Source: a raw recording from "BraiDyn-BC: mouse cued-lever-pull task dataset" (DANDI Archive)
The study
Water-restricted, head-fixed mice learn over 15 sessions to pull a lever with the right forelimb within 1 s of a tone and hold it for a water drop, while the dorsal cortex is imaged. The collection (25 mice) was made to relate cortex-wide activity to movement and learning.

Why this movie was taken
It is one clip of many, not chosen for its content: training day 9, male VGluT1-Cre::Ai162 mouse VG1-GC#60, 121 days old, awake. GCaMP6s in excitatory neurons reports population calcium, not single cells, through intact skull. Left panel: blue-excited fluorescence, fixed contrast. Right panel: blue minus violet dF/F against each pixel's 25th percentile in the clip, -4.6% (black) to +20.3% (white); some blood-flow signal remains on vessels. Olfactory bulbs top, visual cortex bottom, left hemisphere left. 199 frames, 0-59.4 s, about 0.3 s apart, each averaging 9 raw frames, so faster events blur. No scale. Tones (0.2 s): 3.9 and 58.4 s (successful pulls), 25.9 and 44.8 s (pulls too short). Water: 4.8 and 59.3 s. Longer pulls include 4.7-7.0 and 52.7-53.8 s, with many brief ones between; licks mainly 4.7-6.4, 27.3-28.2 and 58.6-59.4 s.

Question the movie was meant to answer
How, if at all, does activity across the dorsal cortex vary with tones, lever pulls, licking, water and body movement?

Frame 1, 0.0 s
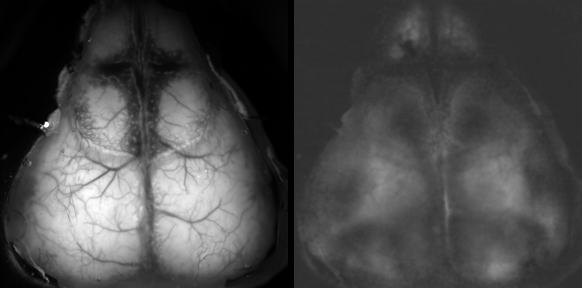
The dorsal cortex of this mouse is a sheet of linked areas: frontal motor fields that plan and drive forelimb and tongue movements, somatosensory fields behind and lateral to them that receive touch and limb feedback, retrosplenial cortex along the midline, and visual cortex at the back. Excitatory neurons exchange signals within and across the hemispheres, and when they fire, calcium enters and GCaMP6s brightens, then fades over roughly a second. Each patch therefore pools thousands of cell bodies and their processes, mostly in the upper layers. The experiment asks how tone, right-forelimb pull, water and licking recruit these areas; crossed motor pathways predict a left-sided bias for the pull, which whole-body movement could mask.

Now, almost 4 s before the first tone, the cortex is moderately and unevenly active. Excitatory populations in both hemispheres are raised in roughly matching central patches, probably limb and trunk somatosensory cortex, and in posterior visual patches, stronger on the right; the medial frontal fields sit lower. This symmetry suggests ongoing spontaneous or movement-related activity coordinated through callosal or shared subcortical input. The olfactory bulbs are also slightly raised. The bright midline streak follows the sagittal sinus, so it probably reflects blood, not neurons.

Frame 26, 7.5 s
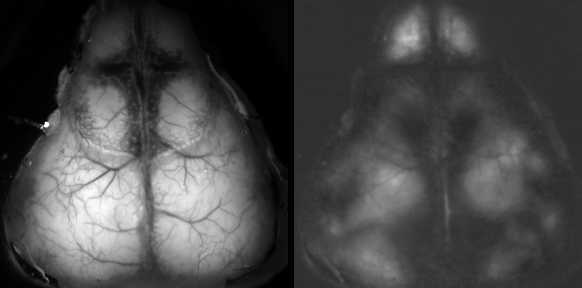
The mouse's cortex goes from relative quiet to broad recruitment around the successful trial. Somatosensory activity fades by 2.4 s while visual patches stay active. At 3.6 s, before the 3.9 s tone and with little body movement on the load sensor, lateral somatosensory patches (probably whisker or face) and weak posterior midline activity appear, so this is spontaneous or face-related rather than tone-evoked.

At 4.2 s, just after the tone, excitatory neurons in frontal, limb/trunk and visual cortex rise on both sides, before the first recorded pull and lick (both 4.7 s). Similarly widespread bilateral activity preceded movement in another head-fixed task (PMC8324299), so this is probably preparation or early unregistered movement, with a tone response also possible. A left limb focus stands out at 4.5 s, and by 4.8-5.4 s the left, probably forelimb, patch modestly leads (about 14% against 10%), as crossed control of the right forelimb predicts, on top of a strong bilateral response. A medial frontal patch on each side stays near baseline.

Frontal signal falls from 5.7 s, while licking and the hold continue. Forelimb signal holds near 11% and declines only after lever release at 7.0 s, which fits limb feedback plus slow GCaMP6s decay. The olfactory bulbs, quiet at 5.1 s, are strongly active by 6.3 s and remain so, probably reflecting sniffing, though breathing is not measured here.

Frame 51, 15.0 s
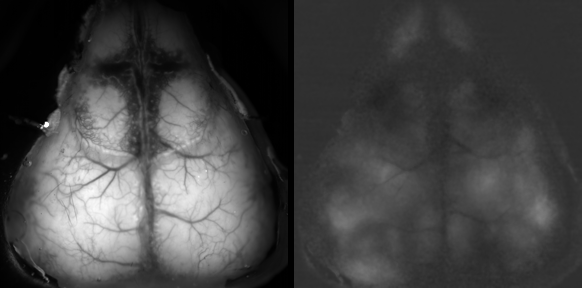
With no tone or water in this interval, the cortex still switches between bilateral patterns, and some of the switches follow uncued movements. The post-reward limb/trunk somatosensory response fades by 9.9 s. An uncued pull with brief licking (10.3-10.8 s) then recruits frontal cortex on both sides, peaking at 10.5 s, and limb/trunk cortex, peaking near 9% at 10.8-11.1 s with at most a slight left lead. This is the trial pattern in a weaker form, without cue or reward. Frontal signal fades first again; limb/trunk cortex is still high at 11.4 s and falls by 12.6 s. The olfactory bulbs dim, rebound at 11.1-11.4 s as the pull ends and reach baseline by 13.8 s, which fits sniffing after the movement.

The pattern then changes. At 13.8 s, posterior medial cortex (probably retrosplenial and medial visual) and left visual cortex are active, while right visual cortex, below baseline at 12.6 s, stays low. A brief pull at 14.4 s is followed by a small limb rise, larger in left forelimb cortex (about 7% against 4%). By 15.0 s, posterolateral patches on both sides, probably whisker or neighbouring parietal cortex, and a right central patch dominate, perhaps from whisking. The sinus streak has gone and surface vessels look darker, consistent with changing blood signal.

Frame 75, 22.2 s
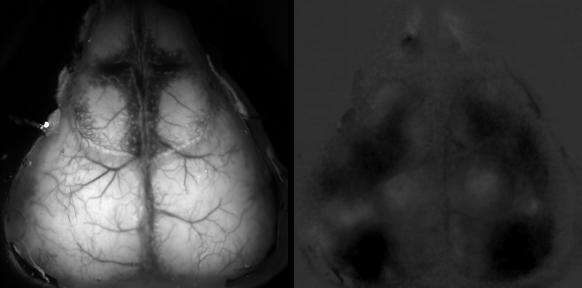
With no tone or water, the cortex moves from separate regional bursts toward a quieter state. At 16.2 s, excitatory neurons in right visual cortex fire strongly while the left barely responds, the reverse of the imbalance at 13.8 s. The two visual cortices can therefore act separately, perhaps through spontaneous activity or unequal visual input. The burst is gone by 17.4 s, when the olfactory bulbs and central limb/trunk patches are modestly active, shortly after a brief pull at 16.8 s.

At 18.6 s, activity shifts to both visual regions, strongest around their edges and probably including higher visual areas, while somatosensory cortex drops below baseline, especially on the right. Only posterior medial patches stay clearly raised at 19.8 s. Another brief pull at 21.0 s is accompanied by a limb/trunk rise on both sides, slightly larger in left forelimb cortex (about 5% at 21.3 s), and then by the bulbs, with almost no frontal response, so a small pull need not recruit frontal cortex visibly.

By 22.2 s, core visual cortex and lateral sensorimotor bands on both sides are well below baseline, with weak limb/trunk patches remaining from that response. This probably reflects synchronized low firing, perhaps during quiet wakefulness, although residual blood signal could deepen the dips.

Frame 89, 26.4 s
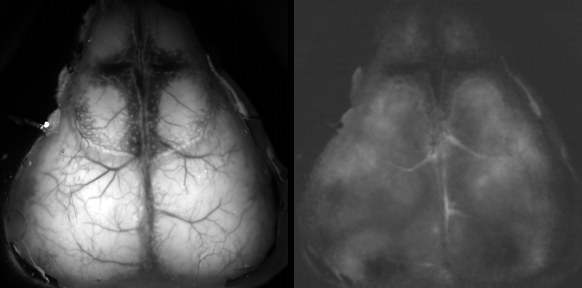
The cortex goes from quiet with isolated bursts to broad bilateral activation within about 0.5 s of the 25.9 s tone. Before it, both visual cortices fire together at 23.1 s, spreading to medial visual cortex by 23.4 s, then right visual cortex fires alone at 24.3 s; so visual bursts can be shared or one-sided. At 24.9 s, matching lateral frontal motor patches brighten while limb/trunk somatosensory cortex dips further below baseline. A weaker version accompanies the 23.1-23.4 s burst. Frontal activity can therefore rise without the somatosensory drive seen in the rewarded trial, perhaps during preparation or a small orofacial movement; the load sensor shows little body movement here. By 25.8 s it has faded, so the tone arrives in a low state.

At 26.4 s, excitatory populations in frontal and lateral somatosensory cortex are raised on both sides, and the olfactory bulbs modestly, while core visual cortex changes little. A brief pull (26.1 s) and a single lick contact (26.2 s) have already occurred, and body movement is high, so tone-driven arousal and movement cannot be separated, but neither water nor sustained licking is needed. The sinus and its veins brighten first, at 26.1 s, so blood may add to the diffuse rise.

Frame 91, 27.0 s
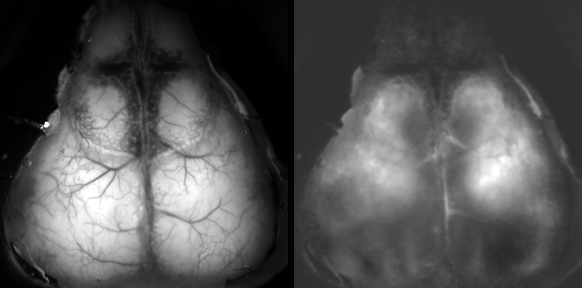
The tone-trial response grows into a strong sensorimotor activation on both sides, after only a brief pull and a single lick contact and before the 27.3 s lick bout. At 26.7 s, excitatory neurons in the right limb/trunk somatosensory cortex lead. By 27.0 s the left counterpart and both lateral frontal motor fields have risen too, but the right somatosensory patch stays strongest (about 18% against 12-15%). That is opposite to the left bias expected from a right-forelimb pull, so feedback from the left limbs or trunk, perhaps a postural adjustment, probably contributes; the load sensor shows body movement about twice the session average. Slow GCaMP6s build-up means firing may have begun earlier.

The medial frontal patches rise much less, to about 5%, so their weak recruitment recurs without water. Visual cortex does not join, with its right core still dim. The olfactory bulbs fade, separating them from somatosensory drive here. The bridging veins dim relative to their surroundings as cortex brightens, which makes blood a poor explanation for this growth.

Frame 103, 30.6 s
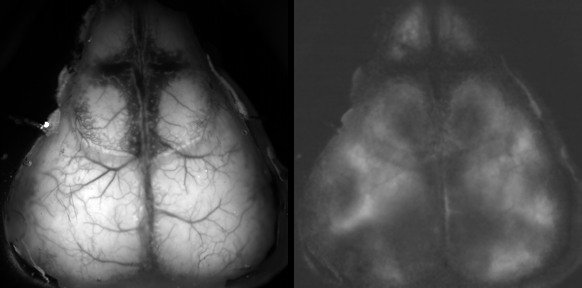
The sensorimotor response peaks during licking and repeated pulls, and its balance shifts from right to left. Limb/trunk somatosensory cortex is nearly even across the hemispheres by 27.6 s. By 28.2 s, excitatory neurons in the left, probably forelimb, patch lead slightly, with lateral frontal motor cortex also high on both sides. The lever is pulled at 27.2-27.6, 28.2-28.6 and 29.1-29.7 s, so this order fits right-forelimb feedback taking over from an earlier postural component, on top of bilateral licking drive. The medial frontal patches also rise, but to less than half the lateral frontal signal.

After licking stops at 28.2 s, frontal activity fades faster than somatosensory activity, although no water was given. The later pulls probably help to sustain the somatosensory part. The olfactory bulbs rise from 27.6 s and stay bright through 30.0 s as cortex declines, again consistent with sniffing around and after movement.

By 30.6 s, the remaining activity lies in bands bordering a low lateral patch on the left, probably whisker cortex, and in lateral right cortex. Posterior right visual cortex has become active, more than the left, showing another unequal visual response.

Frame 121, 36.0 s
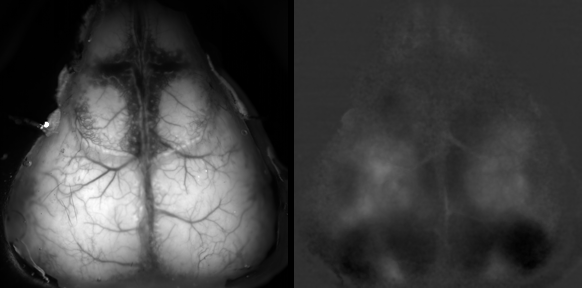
With no tone, water or licking, the cortex passes from the fading trial response into a visual episode and then a somatosensory one tied to brief uncued pulls. The visual lead switches sides: the right is stronger at 31.5 s and the left by 33.3 s, while lateral, probably whisker, patches stay raised and right limb/trunk cortex dips.

From 33.9 s, as the mouse makes short pulls (33.8, 34.3-34.6 and 34.9 s), excitatory neurons across somatosensory cortex become active on both sides. The left, probably forelimb, cortex peaks at 34.5 s at about twice the right (10% against 5%), which fits crossed drive or feedback from the right forelimb; the difference narrows by 35.1 s. The olfactory bulbs, at or below baseline at 33.3 s, rise with them, then both fade by 36.0 s, so movement with sniffing is a likely shared cause. Lateral frontal motor cortex stays low, the reverse of 24.9 s, so forelimb cortex can respond to small pulls without strong frontal activity.

Visual cortex meanwhile falls far below baseline on both sides, sparing small posterior patches. The sharp edges suggest area-specific reduced firing, perhaps inhibition or loss of shared drive, though residual blood signal could deepen it.

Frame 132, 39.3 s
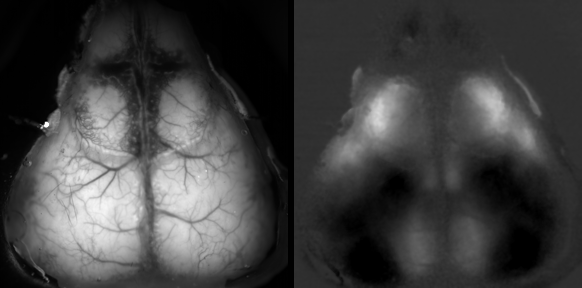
With no tone, water or licking, the cortex passes through a back-to-front sequence into its strongest frontal activation outside a tone trial so far. At 37.2 s, shortly after a brief pull (36.5 s), excitatory neurons along the posterior edge of somatosensory cortex fire on both sides, with a brief olfactory bulb rise. By 38.1 s activity lies in the visual areas, stronger on the right and ring-shaped there, suggesting that higher visual areas surround a less active core.

By 38.7 s both lateral frontal motor fields are strongly active while limb/trunk somatosensory cortex drops well below baseline. At 39.3 s frontal activity, now 10-14%, extends into lateral, probably mouth, cortex; paired medial and posterior medial patches, probably partly retrosplenial, also rise, while core visual cortex falls. This repeats the 24.9 s pattern more strongly. The load sensor is close to its lowest here and no pull or lick is recorded, so the body is nearly still; preparation or a face movement that misses the lick sensor could raise frontal firing. Limb/trunk cortex also falls in the uncorrected fluorescence at 38.7 s, so blood correction does not create the dip.

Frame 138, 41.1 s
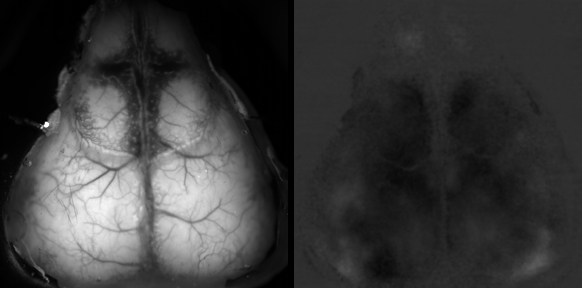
The frontal burst ends and the cortex settles into a widespread low state, with no tone, water or licking. Lateral frontal and mouth-area signals have passed their peak but are still high at 39.6 s, and they fade on both sides by 40.5 s. The signal halves in about 0.5 s, close to GCaMP6s decay itself, so most of the frontal firing probably stopped by about 39.6 s. The paired medial, probably retrosplenial, patches outlast the frontal peak slightly, with the right one strongest at 39.6 s.

As frontal activity falls, limb/trunk cortex recovers to near baseline by 39.9 s, and at 40.2 s it rises slightly above it, more in left forelimb cortex, with a brief pull at 40.1 s; activity also extends back along lateral somatosensory cortex. The recovery begins before that pull, so the dip seems to belong to the frontal state, perhaps through inhibition or reduced body feedback. Core visual cortex recovers later. The olfactory bulbs rise by 40.5 s, possibly with sniffing.

By 41.1 s most of the cortex, including medial frontal and limb/trunk areas, is below baseline, while posterolateral patches appear, strongest on the right. The sinus and a vein stand out, so blood signal may deepen this dip.

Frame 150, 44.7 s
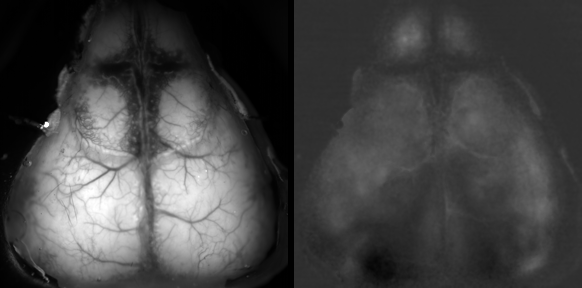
The cortex passes from the low state through midline, frontal and visual bursts to a broad sensorimotor rise around the second tone of a short-pull trial. At 41.4 s, paired midline strips, probably retrosplenial and medial visual, fire together. Small lateral frontal patches on both sides persist near baseline until 43.2 s, weakening at 42.3 s, while limb/trunk cortex reaches its deepest dip at 42.6-43.2 s. This weakly repeats the frontal-high, somatosensory-low pattern. Body movement is low and no pull or lick is recorded, which fits a still body with reduced limb feedback; the uncorrected fluorescence dips too.

Both visual cortices then fire strongly, the left first at 43.2 s and the right more at 43.5 s. This resembles the shared burst at 23.1 s more than the one-sided ones, suggesting common drive. By 44.1 s lateral visual cortex is below baseline; the uncorrected fluorescence falls as fast, so very brief firing is likelier than blood.

Frontal activity meanwhile spreads medially and backward, and the olfactory bulbs rise. By 44.7 s frontal and lateral somatosensory cortex are broadly raised. This frame's averaging includes the 44.8 s tone, but the bulb and lateral rises began by 44.4 s, so movement or arousal with sniffing probably preceded it.

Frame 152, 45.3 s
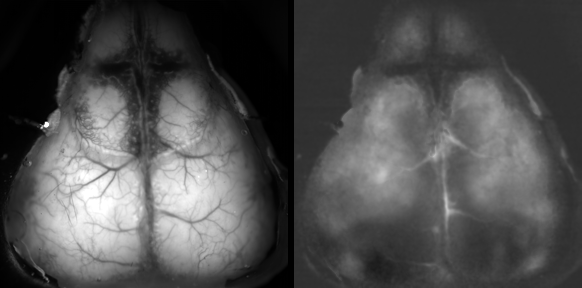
The cortex turns the rise that began before the 44.8 s tone into a strong bilateral sensorimotor activation. Within about 0.5 s of the tone, excitatory populations in lateral frontal motor and limb/trunk to lateral somatosensory cortex climb on both sides, while the medial frontal patches rise less and core visual cortex stays low. This resembles the first short-pull trial, but no lick is recorded here, so lick-spout contact is not needed. The first recorded pull comes only at 45.4 s, so much of the rise reflects preparation, postural movement or a forelimb movement too small to register.

A focal patch in left somatosensory cortex, probably forelimb, is the strongest by 45.0 s and grows further by 45.3 s (about 13% against 9% on the right), with a more diffuse counterpart on the right. That fits crossed drive or feedback as the right forelimb starts to move, unlike the right lead at 26.7 s, though the patch lies near a vein. The olfactory bulbs begin to fade as cortex rises.

The sinus and bridging veins brighten sharply, as at 26.4 s. Movement-related change in venous blood is likely and may inflate the diffuse rise.

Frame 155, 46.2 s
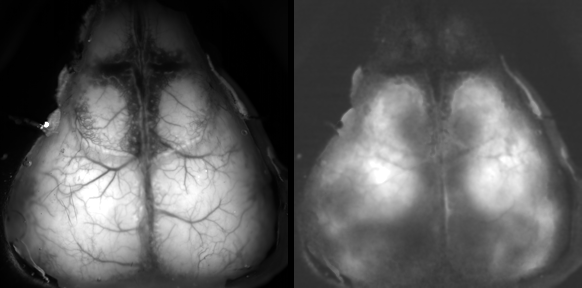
The tone-trial response becomes a strong, nearly symmetric limb/trunk somatosensory activation by 46.2 s, about 1.4 s after the tone. Excitatory neurons in the left, probably forelimb, patch lead at 45.6 s (17% against 13%), between the brief pulls at 45.4 and 45.9 s. A right focus then joins, and by 45.9 s activity fills sharply bounded limb/trunk territory on both sides. The left lead fits the right-forelimb pull, while the right side's catch-up suggests bilateral postural movement, callosal spread or both. Because GCaMP6s accumulates calcium slowly, this climb probably reflects sustained or repeated firing, perhaps as limb feedback continues after the short pulls.

Lateral frontal cortex climbs too, to about 14%, below the limb peak of about 20%. Medial frontal patches and retrosplenial cortex rise far less, to about 6%, and core visual cortex stays dim, though a lateral band beside right visual cortex brightens. The olfactory bulbs fall to or below baseline by 45.6 s, so they do not share this drive.

The sinus and bridging veins dim relative to cortex while the patches grow, with vessels dark across them. This weakens my earlier concern that the nearby vein explained the left focus.

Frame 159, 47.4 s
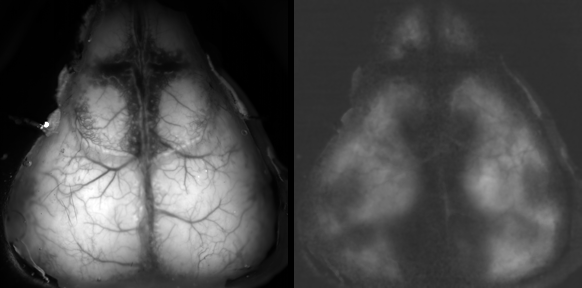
The cortex passes its post-tone peak, and the somatosensory lead crosses from left to right as the response winds down. At 46.5 s, excitatory neurons in a right focus match the left, probably forelimb, patch (about 20% each), and the right focus leads from 46.8 s. It lies nearer the midline than the left patch, so it is probably hindlimb or trunk cortex. It outlasts the left patch through 47.4 s, which fits feedback moving from the pulling limb to a left-sided postural adjustment, rather than a callosal copy of the left focus.

Sensorimotor signals then fall on both sides within about a second, as expected if most firing stops and GCaMP6s decays. Medial frontal and retrosplenial cortex dim too, so a shared arousal or blood component may also be fading.

Visual cortex behaves differently: its lateral part rises on the right at 46.5 s and, more weakly, on the left by 47.4 s. The olfactory bulbs brighten from 46.8 s as cortex declines. No lick is recorded in this trial, so this delayed bulb rise, probably sniffing, does not require spout contact.

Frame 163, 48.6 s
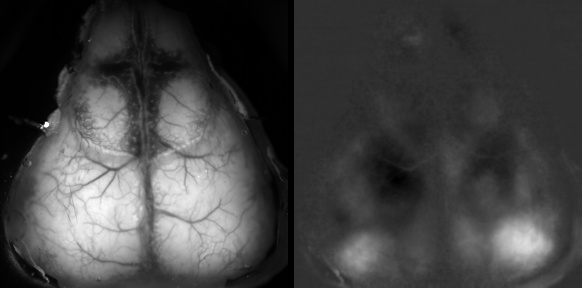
The cortex hands over from somatosensory to visual activity as the short-pull response ends. The left, probably forelimb, patch fades quickly, while the right hindlimb/trunk focus stays distinct through 48.0 s, extending its late lead. From 48.0 s, excitatory neurons across both visual cortices build up together, and the right becomes clearly stronger by 48.6 s. Activity now fills the right core, which was dimmer than its surround at 47.4 s. Shared drive, such as an arousal shift or a visual change, could start both, with unequal local input setting the imbalance.

Somatosensory cortex falls below baseline by 48.6 s, deepest on the left near the earlier forelimb focus. The uncorrected fluorescence returns to about its resting level with little undershoot, so most of this dip probably comes from blood flow after strong activity and its imperfect correction rather than reduced firing; the vein standing out there supports this. A weak midline, probably retrosplenial, rise appears. The olfactory bulbs fade, the right before the left, so probable sniffing drive does not accompany the visual burst.

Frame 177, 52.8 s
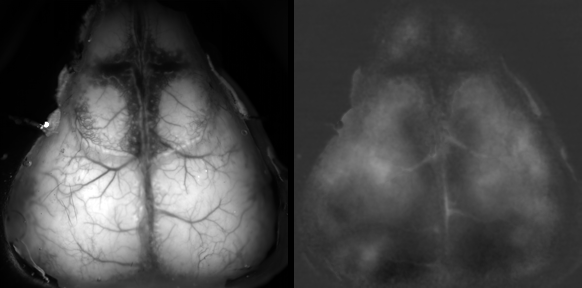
The cortex goes from a visual episode with suppressed somatosensory signal into a broad sensorimotor rise at the start of an uncued long pull (52.7 s). Both visual cortices stay active through 49.2 s, then weaken unevenly. Limb/trunk somatosensory signal is deeply low at 49.2 s, when body movement is minimal. A brief pull at 49.8 s then evokes paired limb foci at 50.1-50.7 s, larger in left forelimb cortex, as crossed control predicts. The signal falls again on both sides by 51.3 s, while midline, probably retrosplenial, cortex, low at 50.7 s, recovers. The uncorrected fluorescence drops far less in both dips, so blood correction probably deepens them; quiet posture with little limb feedback may explain the rest.

The limb foci return weakly at 52.2 s, before the pull, perhaps with preparatory or brief movements. By 52.8 s lateral frontal and somatosensory populations rise on both sides, strongest in left, probably forelimb, cortex, as visual cortex is weaker and the olfactory bulbs rise. No tone is present, so movement-related drive can produce this pattern without one, although the brightened sinus suggests a venous blood change inflates it.

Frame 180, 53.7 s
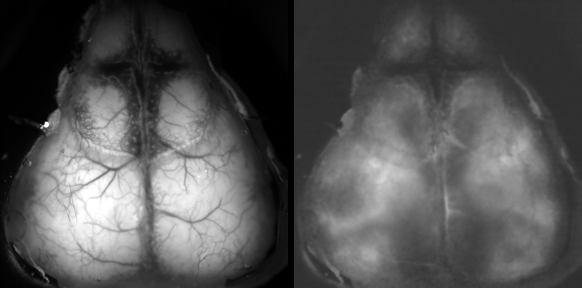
The cortex sustains and widens its sensorimotor activation while the mouse holds the lever in this uncued pull. Excitatory neurons in the left, probably forelimb, focus stay strongest and climb through 53.4 s, with activity filling the limb/trunk cortex around them. The right side rises more diffusely. This left lead resembles the 44.8 s trial but comes without a tone, fitting crossed drive or feedback from the right forelimb, with postural movement probably adding the bilateral part. Lateral frontal cortex rises, then levels off by 53.4 s, while medial frontal patches again lag.

From 53.4 s activity extends backward into a band behind the still-low left lateral, probably whisker, patch, likely posterior parietal or anterior higher visual cortex. Posterolateral visual areas also brighten on both sides, though medial visual cortex remains low. The olfactory bulbs dim at 53.1-53.4 s and rebound at 53.7 s, out of step with the steady cortical rise. The left bridging vein dims as the focus grows, so venous signal poorly explains that growth.

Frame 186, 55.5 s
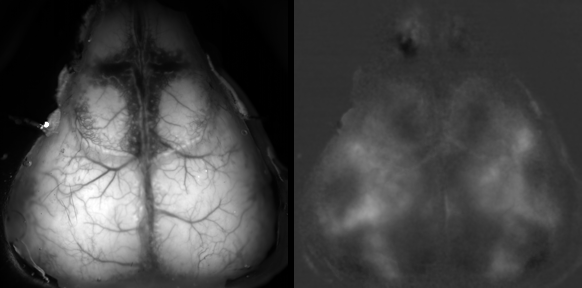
As the uncued pull ends at 53.8 s, the cortex winds down unevenly, and activity shifts from forelimb feedback areas to more posterior ones. Lateral frontal motor cortex fades first, mostly by 54.6 s. The left, probably forelimb, focus is still bright at 54.0 s but then blurs into its surroundings. Frontal activity thus fades before somatosensory activity here without a main lick bout, so that order need not reflect the end of licking.

The band behind the left whisker patch becomes the strongest site by 54.6 s, with a right counterpart, and persists at 55.5 s. That outlasts simple GCaMP6s decay, so excitatory neurons there probably keep firing, perhaps in posterior parietal or anterior higher visual cortex. Narrow posterior visual strips persist too. Far-lateral somatosensory foci, probably face or mouth, stand out from 54.6 s on the right and later, more weakly, on the left.

The left olfactory bulb outlasts the right, then a small spot falls below baseline by 55.5 s; so local a dip could be blood or inhibition.

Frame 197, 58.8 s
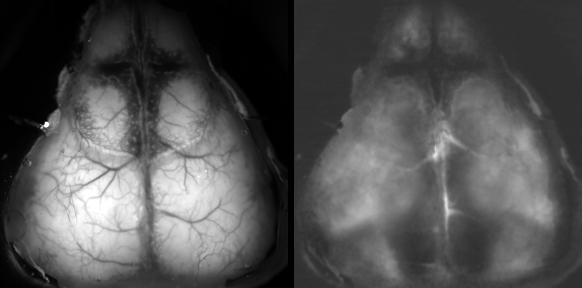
The cortex goes from a brief lull into a whisker-area and olfactory rise that starts before the 58.4 s tone, then broadens just after it. Somatosensory activity fades by 56.7 s. The bulb dip, which I called local, involves both bulbs by 56.1 s, so reduced sniffing drive is likelier than a one-sided blood effect.

Excitatory neurons in lateral visual areas build on both sides by 57.0 s. By 57.6 s the lateral somatosensory cortex follows, including the left whisker patch that stayed low during the long pull, as the bulbs rebound. Whisking coupled to sniffing, perhaps with arousal, could drive both.

At 58.8 s, after the tone and with licking begun at 58.6 s but water not yet delivered, lateral frontal and limb cortex rise nearly symmetrically, while medial frontal, retrosplenial and medial visual cortex rise less. Reward is therefore not required, and neither is a registered pull, which comes only at 59.2 s; tone, licking and preparatory or postural movement remain inseparable. The sinus flares as in both short-pull trials, so a venous blood change may inflate this diffuse step.

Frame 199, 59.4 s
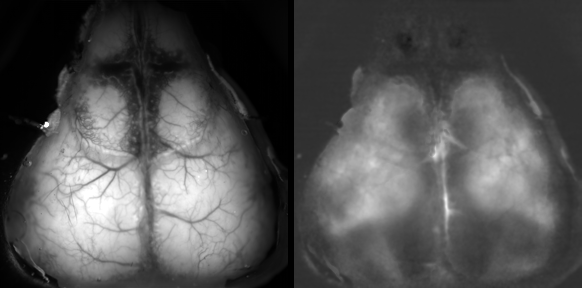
The cortex concentrates the diffuse post-tone rise into a bilateral sensorimotor pattern as the mouse licks and then begins its recorded pull at 59.2 s. Excitatory neurons in limb/trunk somatosensory and lateral frontal motor cortex climb steadily on both sides through 59.4 s, while lateral visual signals fade. The medial frontal patches level off near 4%, and retrosplenial signal rises only modestly beside the bright sinus. Much of this climb precedes both the pull and the 59.3 s water, so it cannot be a response to reward, and the final frame is too early to show one.

The right limb/trunk focus is at least as strong as the left, so there is no clear left bias at the start of this right-forelimb pull; licking and postural movement probably add bilateral drive. The left whisker patch falls behind its surroundings, and the olfactory bulbs drop below baseline by 59.4 s, so the earlier probable whisking and sniffing drive seems to lapse, as the bulbs did after 44.8 s. The bridging veins dim relative to their surroundings as cortex brightens, which weakens venous signal as the cause of this continued growth.

